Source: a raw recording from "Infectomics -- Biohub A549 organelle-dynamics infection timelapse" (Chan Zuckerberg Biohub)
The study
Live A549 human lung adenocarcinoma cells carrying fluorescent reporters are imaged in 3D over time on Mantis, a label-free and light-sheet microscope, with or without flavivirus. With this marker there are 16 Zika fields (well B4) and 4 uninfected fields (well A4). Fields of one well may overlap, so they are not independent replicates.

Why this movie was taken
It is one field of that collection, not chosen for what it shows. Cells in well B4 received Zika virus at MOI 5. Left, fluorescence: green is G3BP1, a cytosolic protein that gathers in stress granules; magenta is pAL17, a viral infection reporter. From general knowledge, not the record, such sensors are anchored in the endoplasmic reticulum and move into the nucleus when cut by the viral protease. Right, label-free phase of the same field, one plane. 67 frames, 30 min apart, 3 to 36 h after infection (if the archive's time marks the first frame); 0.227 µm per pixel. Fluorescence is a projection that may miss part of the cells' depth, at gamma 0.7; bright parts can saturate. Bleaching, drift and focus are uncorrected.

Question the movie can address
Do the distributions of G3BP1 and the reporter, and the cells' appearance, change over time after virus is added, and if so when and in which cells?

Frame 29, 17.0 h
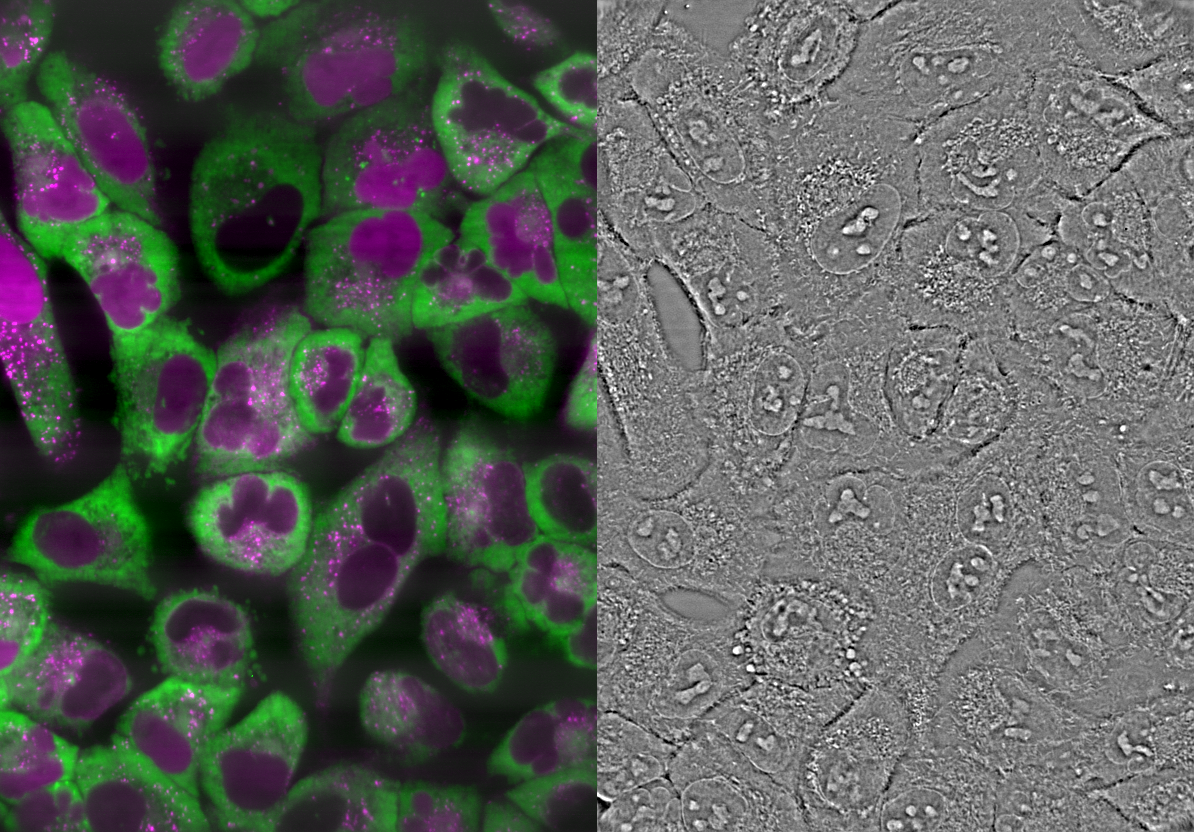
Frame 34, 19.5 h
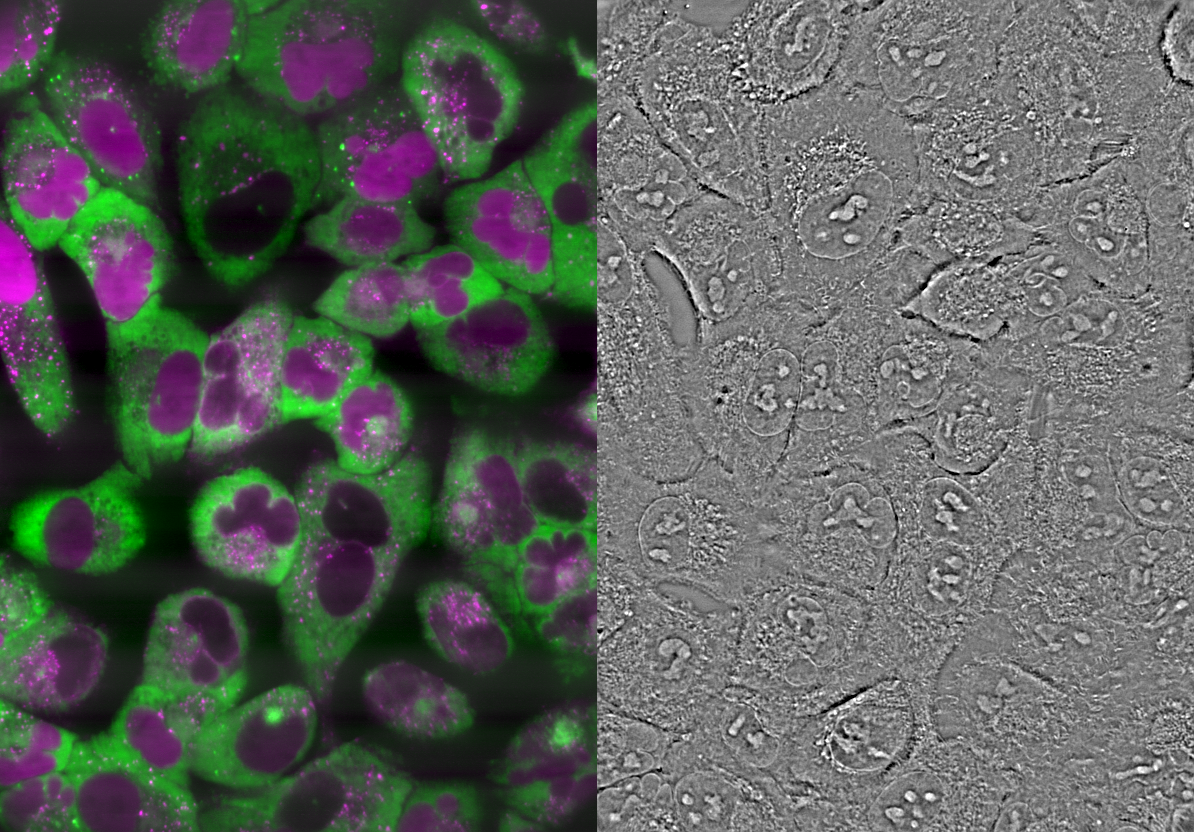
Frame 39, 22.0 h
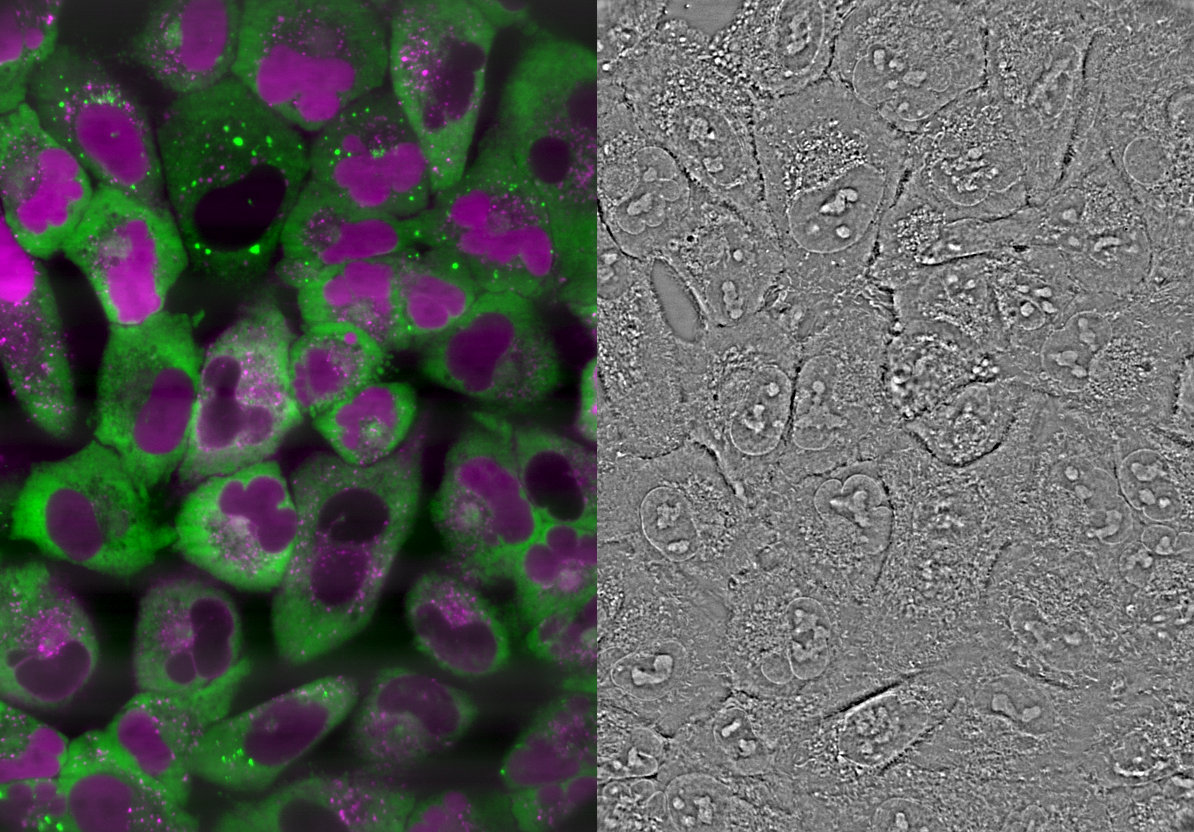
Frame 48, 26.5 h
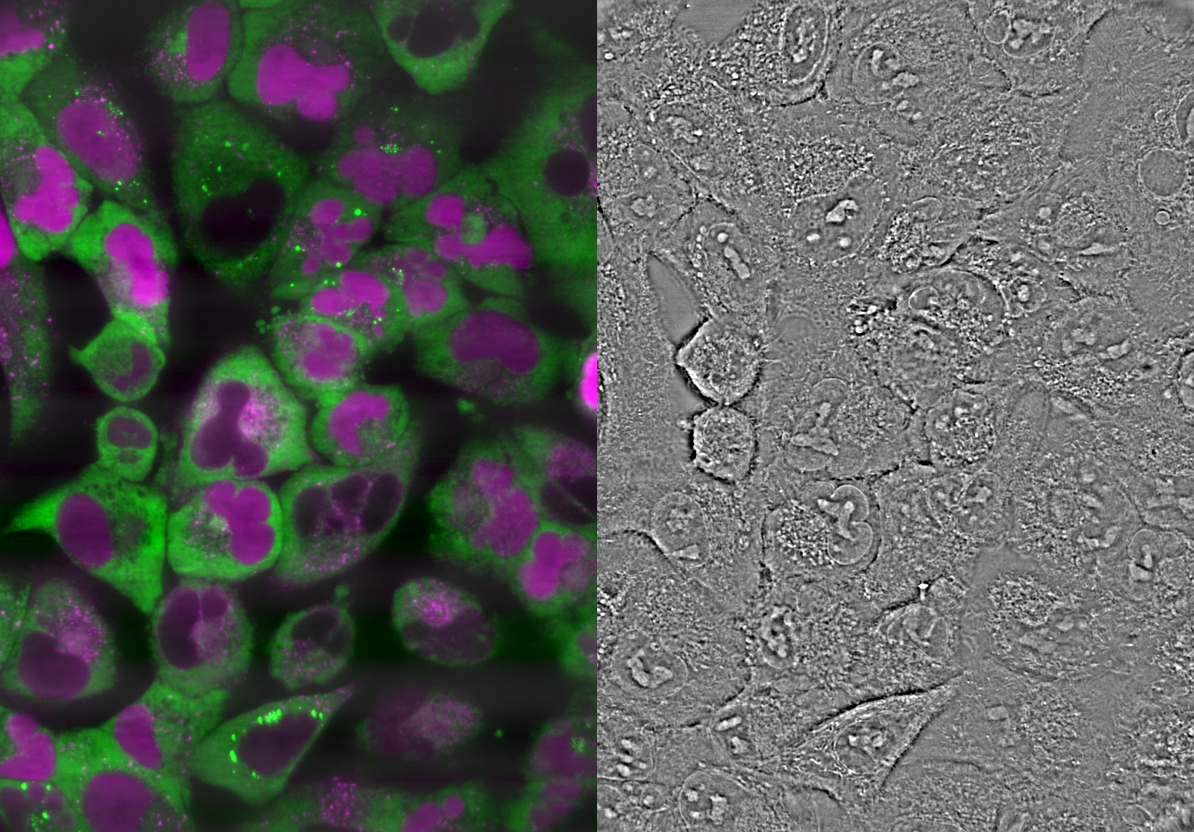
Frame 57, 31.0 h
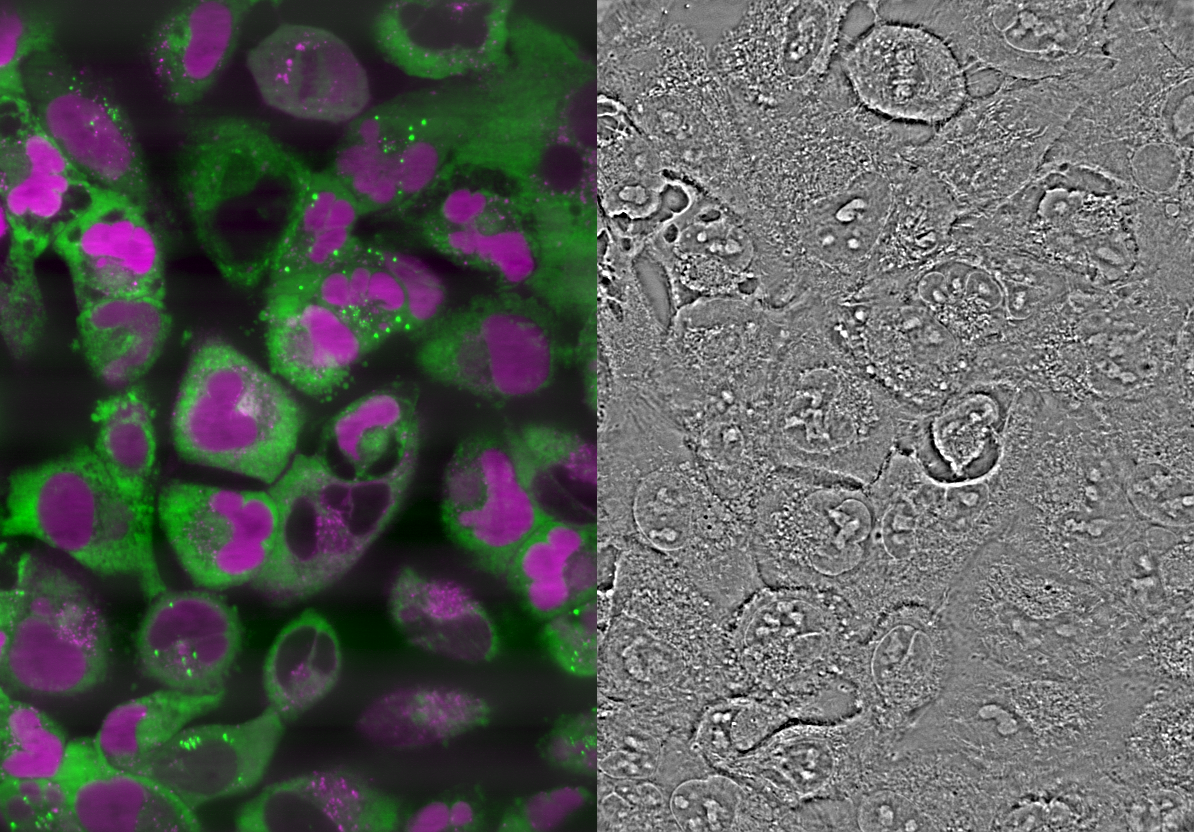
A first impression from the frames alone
G3BP1 alternates between one compact patch beside the nucleus and many scattered granules. Frames: in the upper-central cell a single G3BP1 patch brightens beside the nucleus as granules vanish, then fades as granules return. In the lower cell a similar patch condenses while small granules thin, then shrinks to a faint ring. In the upper lobed central cell a small ring-like G3BP1 patch sits by the nucleus at 32 h, and scattered granules are present from 33 h as the patch weakens. Knowledge: stress granules move and fuse on microtubules, and G3BP1 can bind flavivirus RNA. Inference: patch and granules may exchange one G3BP1 pool, with the patch a centrosomal store, an aggresome-like body, or G3BP1 recruited to a viral membrane cluster. The repeat in three cells, and the full reversal within hours, make a random aggregate less likely. Only the order is visible, not the transfer of molecules.

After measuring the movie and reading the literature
Stress protein gathers beside nucleus, then scatters
In five cells picked from one Zika-treated field, a stress-granule protein gathered in a compact patch beside the nucleus for roughly one to five hours and then dimmed or became dots; in four of the five, more small granules were counted elsewhere in the cell afterwards, but the cause was not tested.

What the patch is made of besides G3BP1, and whether it feeds the granules, could not be tested: there is no viral, centrosomal or aggresome stain, no 3D and no photoconversion.

The patch itself is there. In 5 of 5 selected cells of this field a compact G3BP1 patch beside the nucleus rises and falls. In 4 of 5 more granules are counted after it than at its peak: A 8 to 21, B 2-8 to 14, C 9-13 to 22, D 4 to 12. In E the count does not rise. These cells were chosen because they had a patch, so 4 of 5 is not a frequency.

Alternation is too strong. Granules before and after a patch are clear only in A and B, and in both a dot cluster later returns at the patch site while granules persist. A rough integral does not balance in 3 of 3 cells measured: A gains far more granule signal than its patch loses, while B and D lose a patch with no equal gain.

In the two other infected fields, 4 of 8 detector-picked cells show a patch and 4 show only dots or granules; in two of the four the order is mixed. In three uninfected fields I recognised none, but I looked at the strongest hits and two whole frames per field, and weak patches could have been missed. Granule-like spots rise in infected fields and change little in uninfected ones. All infected fields share one well.

Projection could have shaped part of this. Dots at different depths can merge into a seemingly smooth patch, and a patch can leave the projected depth. The abrupt one-frame falls in B, D and E are open to this; A and C change over several frames. Size reduction can blur dots, and saturation makes B's peak a lower bound. Nothing suggests frame averaging or splicing; no near-identical frames were found.

My best guess is recruitment to the viral perinuclear compartment. The nearest paper opened, PMC6613768, places G3BP1 with Zika dsRNA and replication complexes, and PMC10754076 shows the compartment forming. Later dots might be stress granules, RNase L bodies or viral RNA condensates. A centrosomal or aggresome-like gathering is a serious rival. What may be new is only the live order in single cells; I found it in no paper searched, and the record has no paper.

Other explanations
1. Granules gathering at the centrosome or an aggresome-like body (0.25). For: site; uninfected cells have a small, faint spot there; cells with dots only. Against: patches larger and recognised only in infected fields. Untested.
2. Granule cycling unrelated to the patch (0.1). For: A and B; integrals do not balance; cycling is cited for hepatitis C virus in PMC5531678. Against: does not explain the patch.
3. Depth or projection (0.1 as the main cause; larger for the abrupt falls in B, D and E). Against: A and C change over several frames.
4. RNase L bodies: compatible with the best guess; RNase L shrinks stress granules to small bodies in PMC7008361. No marker here.
5. Reporter bleed-through (<0.03): the patch is visibly green; site reporter ratio does not track it in A, D or E. B's early rise counts against this test but persists without the patch.
6. Expression aggregates (<0.05): reversible, none recognised in uninfected fields.

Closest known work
Nearest: PMC6613768 (passages read): Zika; G3BP1 strongly co-localises with dsRNA and co-sediments with replication complexes. Same: G3BP1 at viral sites. Left as new: the time course in single live cells, if the patch is that site.
PMC5531678 (passages read): Zika; TIAR in perinuclear foci with viral RNA and NS1; cites JEV perinuclear G3BP1 sequestration and HCV granule oscillation. Differs: TIAR, no patch dynamics.
PMC10830107 (passages read): G3BP1 condensation of viral RNA linked to replication-organelle disruption; about 10% of Zika-infected A549 RNase L-knockout cells have granules at 24 h, viral RNA depleted from them. Differs: no live patch-to-granule sequence in the passages read.
PMC10754076 (passages read): live Zika perinuclear compartments. Differs: ER markers.
PMC7008361 (passages read): live G3BP1 with RNase L. Differs: poly(I:C), no viral patch.
PMC12282152 (not opened; abstract): arterivirus recruits G3BP1 to replication sites without true stress granules.

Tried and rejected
Two patch detectors mostly picked thick cytoplasm and single granules, so their counts are not used. The first missed C at frame 58; the second found all five known patches, but its top-40 display for this movie showed only A and B. The permissive granule count was replaced by; boxes can include neighbours. Overlap search gave inconsistent shifts although a known shift was recovered; reporter onset was not resolved. The share of infected cells with a patch was not counted, so 'minority' is withdrawn. 'One to three hours' is widened because E brightened over about 5 h.

